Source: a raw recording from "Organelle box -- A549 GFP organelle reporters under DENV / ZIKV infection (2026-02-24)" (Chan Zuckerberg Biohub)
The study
Live A549 human lung adenocarcinoma cells, each well carrying one GFP-tagged organelle marker, were imaged in 3D every 6 h on a spinning-disk confocal: two uninfected replicate wells, one with Dengue virus and one with Zika virus. The collection allows organelles to be compared with and without infection.

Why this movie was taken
It is one of 17 uninfected control fields for this marker (well A6; the other control well is B6). Left: GFP-tagged PEX3, a peroxisome marker, as a maximum projection that may not span the cells' whole depth. Right: label-free phase, one plane, reconstructed from brightfield. Scale 0.352 µm per pixel. Four frames, at 0, 6, 12 and 18 h after the first frame; in infected wells filming began a few hours after virus was added. Cells can move, divide or detach unseen between frames. Fluorescence is reduced in size, with gamma 0.7 and fixed contrast, and the brightest parts can saturate. Bleaching, drift and focus are uncorrected. Machine-predicted nucleus and membrane channels are not shown. Fields of one well may overlap and are not independent replicates.

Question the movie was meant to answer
Without virus, what do the PEX3 signal (amount, brightness, distribution) and the cells' number, shape and arrangement do over 18 h, if anything, as a baseline for the infected wells?

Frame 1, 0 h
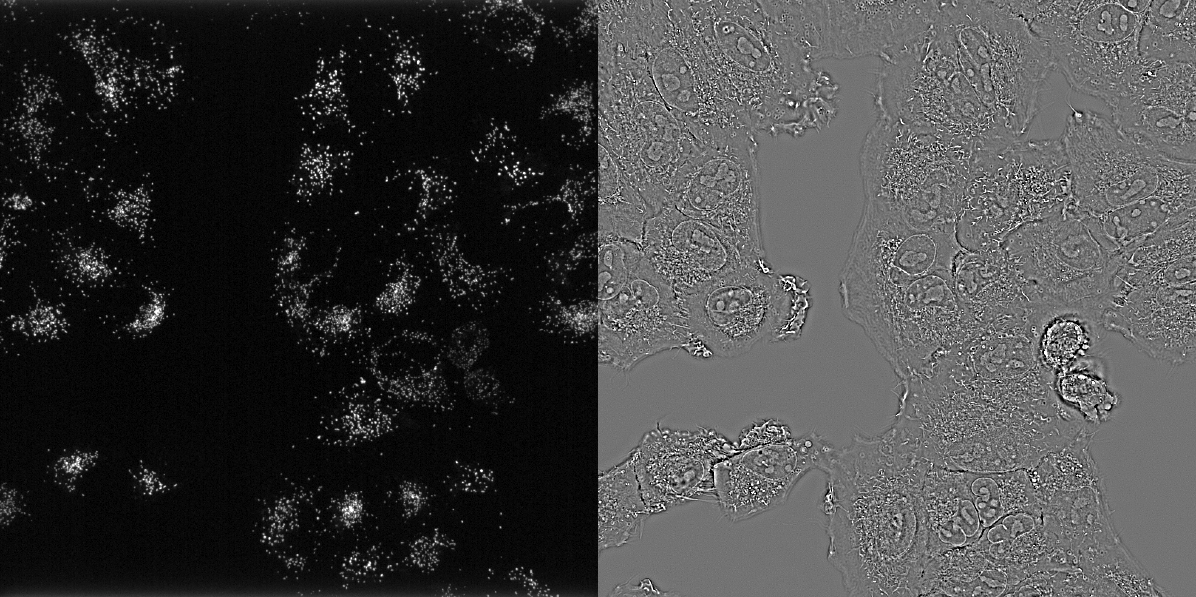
These A549 epithelial cells carry GFP on PEX3, a peroxisomal membrane protein that recruits PEX19 as it delivers newly made membrane proteins, so each bright dot is probably one peroxisome or a tight cluster. Peroxisomes shorten very-long-chain fatty acids, make ether-lipid precursors and handle hydrogen peroxide. They grow, divide and are removed by autophagy, while microtubule motors and tethers set their positions. In other work they also host MAVS antiviral signalling. Dengue and Zika capsid proteins bind PEX19 and lower peroxisome number, although for Zika the loss does not depend on that binding (PMC8874546). This uninfected field tests how much the population changes through growth and culture alone.

At the start, the cells form spread, flattened islands with intact nuclei and prominent nucleoli, and open substrate, about a fifth of the field, leaves them room to spread, migrate and divide. Their peroxisomes are discrete puncta, mostly gathered around nuclei and sparser toward the periphery. One cell at an island edge packs them into a crescent between its nucleus and its ruffled free margin, perhaps reflecting polarity. Density and brightness differ between neighbours, so variation exists without virus. Two adjoining rounded cells carry puncta only about a third as bright as a nearby cell's; they could be recent daughters or dying cells, and their height may put peroxisomes outside the projected depth.

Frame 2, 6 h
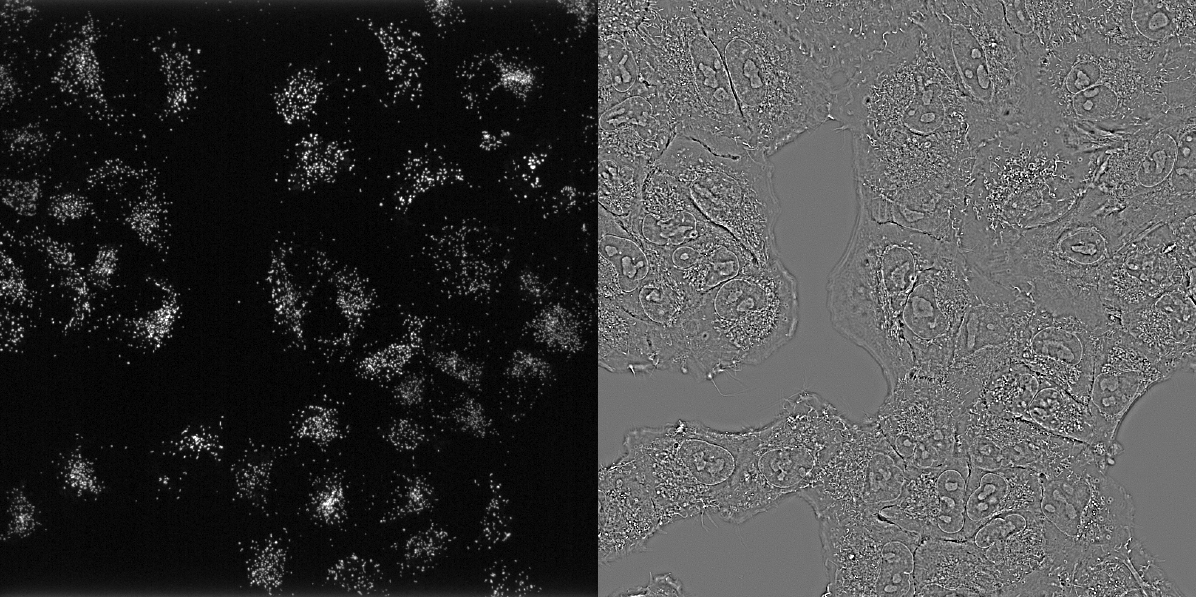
The islands are spreading and merging, as uninfected A549 cells with room to migrate do. Lamellae have advanced into the open substrate, which shrinks from about 22% to 15% of the field: the cleft between the left and right islands narrows and closes downward from its already bridged upper end, a small gap within the right island has sealed, and the small lower-left group now joins the main sheet broadly. Actin-driven protrusion probably drives this.

The two rounded cells are gone. Flattened cells with small dim clusters of PEX3 puncta occupy that area, and two of them have nuclei pressed side by side. Their puncta are brighter than in the rounded cells but still about half as bright as a neighbour's. This favours daughters respreading after mitosis over death, though detachment and replacement by neighbours cannot be excluded.

Peroxisomes remain discrete and mostly perinuclear. Detectable puncta rise by about a fifth as cells cover more of the field, while their typical brightness hardly changes, so the gain mainly reflects more cell-covered area rather than brighter peroxisomes. Cells reposition them: the edge cell has swapped its ruffles for a smooth lamella yet keeps its crescent on the free side, now somewhat broader, so that asymmetry outlasts the ruffling. Across the cleft, two adjoining cells, with a clear boundary between them, now hold theirs in separate arcs flanking their nuclei, probably through microtubule transport as the cells change shape.

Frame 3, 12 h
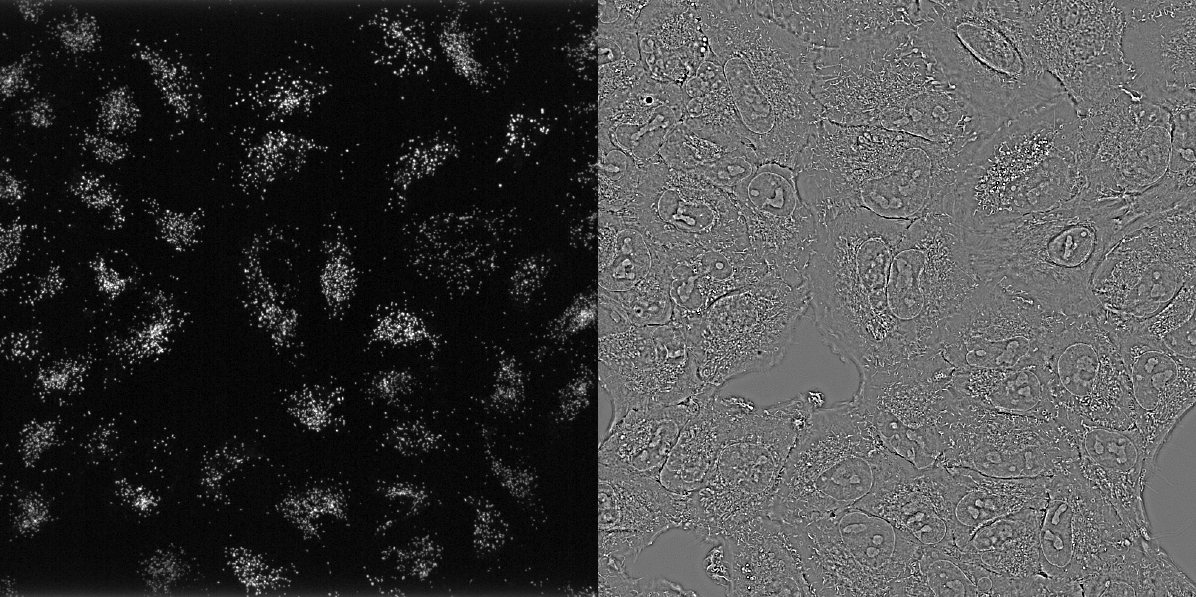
The islands have fused into a nearly continuous sheet, and bare substrate falls to about 3% of the field. Lamellae from both sides have met across the cleft, leaving a small pocket between the edge cell and the lower group, and the lower-left opening has also shrunk. Cells still border open substrate at lower right. Migration and spreading probably did most of this; division may have contributed, but no mitosis is caught.

Peroxisomes remain discrete puncta beside or around nuclei, without field-wide brightening, loss or clumping. Their number rises only modestly, by a little under a tenth, and their local packing is unchanged, so sheet closure does not visibly remodel the population. Cells keep individual patterns: the edge cell, judged by its position facing the pocket, retains its asymmetric cluster, and a broad cell on the right still carries dim, dispersed puncta around its nucleus. The paired nuclei on the far side of the former cleft now lie side by side, with peroxisomes banked on their outer flanks. A dark border runs between the nuclei and the two peroxisome groups stay separate, so these are probably still two tightly apposed cells rather than one binucleate cell.

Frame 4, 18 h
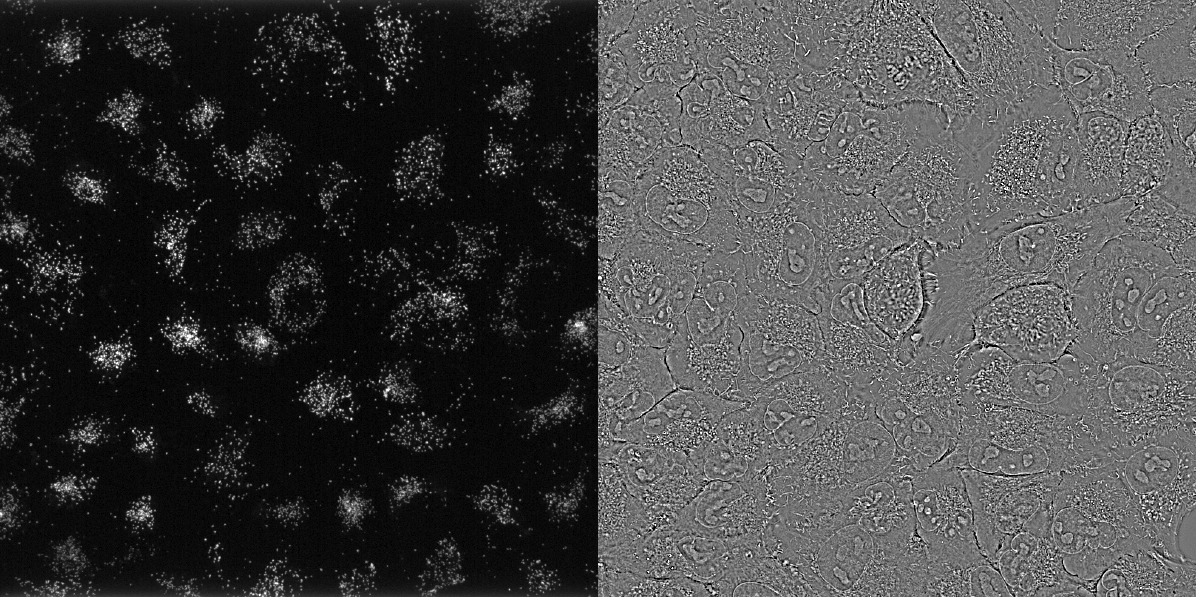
The sheet has closed: cells have filled the central pocket and lower-left opening, and only a sliver of bare substrate remains at the lower right. Nuclei lie closer together. Migration and crowding can explain this; proliferation probably contributes. Near the centre, two cells appear to be pulling in their margins and rounding up, perhaps to enter mitosis. Both have thick dark borders and a coarse granular interior in which no nuclear outline or nucleoli can be made out. One, about 20 by 33 µm, trails spikes that are probably retraction fibres across a thin lamella, apparently that of the broad cell with dim puncta. Cells entering mitosis elsewhere disassemble adhesions, retract and leave such fibres (PMC9106588). DNA is unlabelled and detachment or contraction could look similar, so mitosis is not proven.

Peroxisomes stay punctate. Their number is within about 5% of the 12 h value and typical puncta are slightly dimmer, which bleaching or focus could also cause. Compact juxtanuclear clusters are common, but the typical crowding of puncta has not changed across the field, so closure has not generally gathered them. The spiky-edged cell spreads dim puncta in a ring around a sparse centre, and its partner holds an arc, as expected if chromosomes or a spindle exclude them; two clusters at the spindle poles, described from metaphase in HEK293 and HeLa cells (PMC2633614), are not seen. The edge cell's crescent is gone from the former pocket border, where compact clusters now sit, but neither it nor the paired cells can be followed securely. The baseline is therefore closing, crowding cells with variable peroxisome positions but no obvious depletion.

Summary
Peroxisomes are membrane-bound organelles for lipid and peroxide metabolism. PEX3 helps insert their membrane proteins, so its puncta report where they lie. At 0 h these A549 cells form separate flattened islands with peroxisomes mostly near nuclei; two adjoining rounded cells carry only faint signal. By 6 h lamellae have advanced into open substrate and the islands are merging. Flattened cells with small dim clusters of puncta occupy the rounded cells' former area, favouring respreading after division without proving it. By 12 h the central cleft has shrunk to a pocket, and by 18 h the sheet is almost closed, with nuclei closer together. Bare substrate falls from about 22% of the field to 15%, 3% and under 1%. Migration and spreading probably drove closure, with likely help from division: two cells at 18 h appear to be rounding up, perhaps for mitosis, although no chromosomes are labelled. Peroxisomes stayed punctate throughout. Individual cells moved them, probably through microtubule transport, but their typical packing did not change. No field-wide collapse, aggregation or loss appeared.

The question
Largely answered for this field. Detectable puncta rise by about a third to two-fifths over 18 h, but per cell-covered area they stay within about 10%, and typical punctum brightness falls by roughly a tenth. Their distribution varies between cells, while local packing is unchanged across the field. Nuclei rise from about 40 to 55–60 by approximate eye count, so cell number increases and area per cell shrinks only slightly; division and immigration cannot be separated. Three other control fields, one from this well and two from B6, also gain cell cover and puncta (about a quarter to four-fifths) with unchanged packing, and their punctum brightness stays level or falls by up to a fifth. Total signal in a field therefore tracks cell density. Six-hour gaps prevent secure tracking, and possible saturation, bleaching and incomplete depth coverage make small changes uncertain. Infected wells should be compared per cell and at matched density.

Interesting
1. The edge cell keeps an off-centre peroxisome cluster toward open substrate from 0 to 12 h, outlasting its ruffles. This could reflect front–rear polarity. Persistence is likely, since cell identity rests on position alone; the cause is unknown. Test: image every few minutes with centrosome and microtubule labels, then disrupt microtubules.

2. Dim puncta occur in the rounded cells at 0 h, dispersed in a broad flat cell that can probably be recognised at all four times, and as a ring in the spiky-edged cell at 18 h. These may be different states: cell height or mitotic rounding, wide spreading, or low PEX3 expression. A rounded cell in a B6 control also carries a dim ring, so infected-well cells with this look need not be losing peroxisomes to virus. The patterns are clear, the explanations speculative. Test: full-depth imaging with PMP70 and DNA labels.

3. On the right, a cell at 6 and 12 h has coarse granules, visible in phase, beside its nucleus, in the same region as an arc of PEX3. Lipid droplets, lysosomes or lamellar bodies could share this zone with peroxisomes, perhaps for lipid exchange. Regional overlap is fairly sure, but individual puncta do not clearly coincide with granules, and contact is unknown. Test: organelle dyes with high-resolution 3D or electron microscopy.

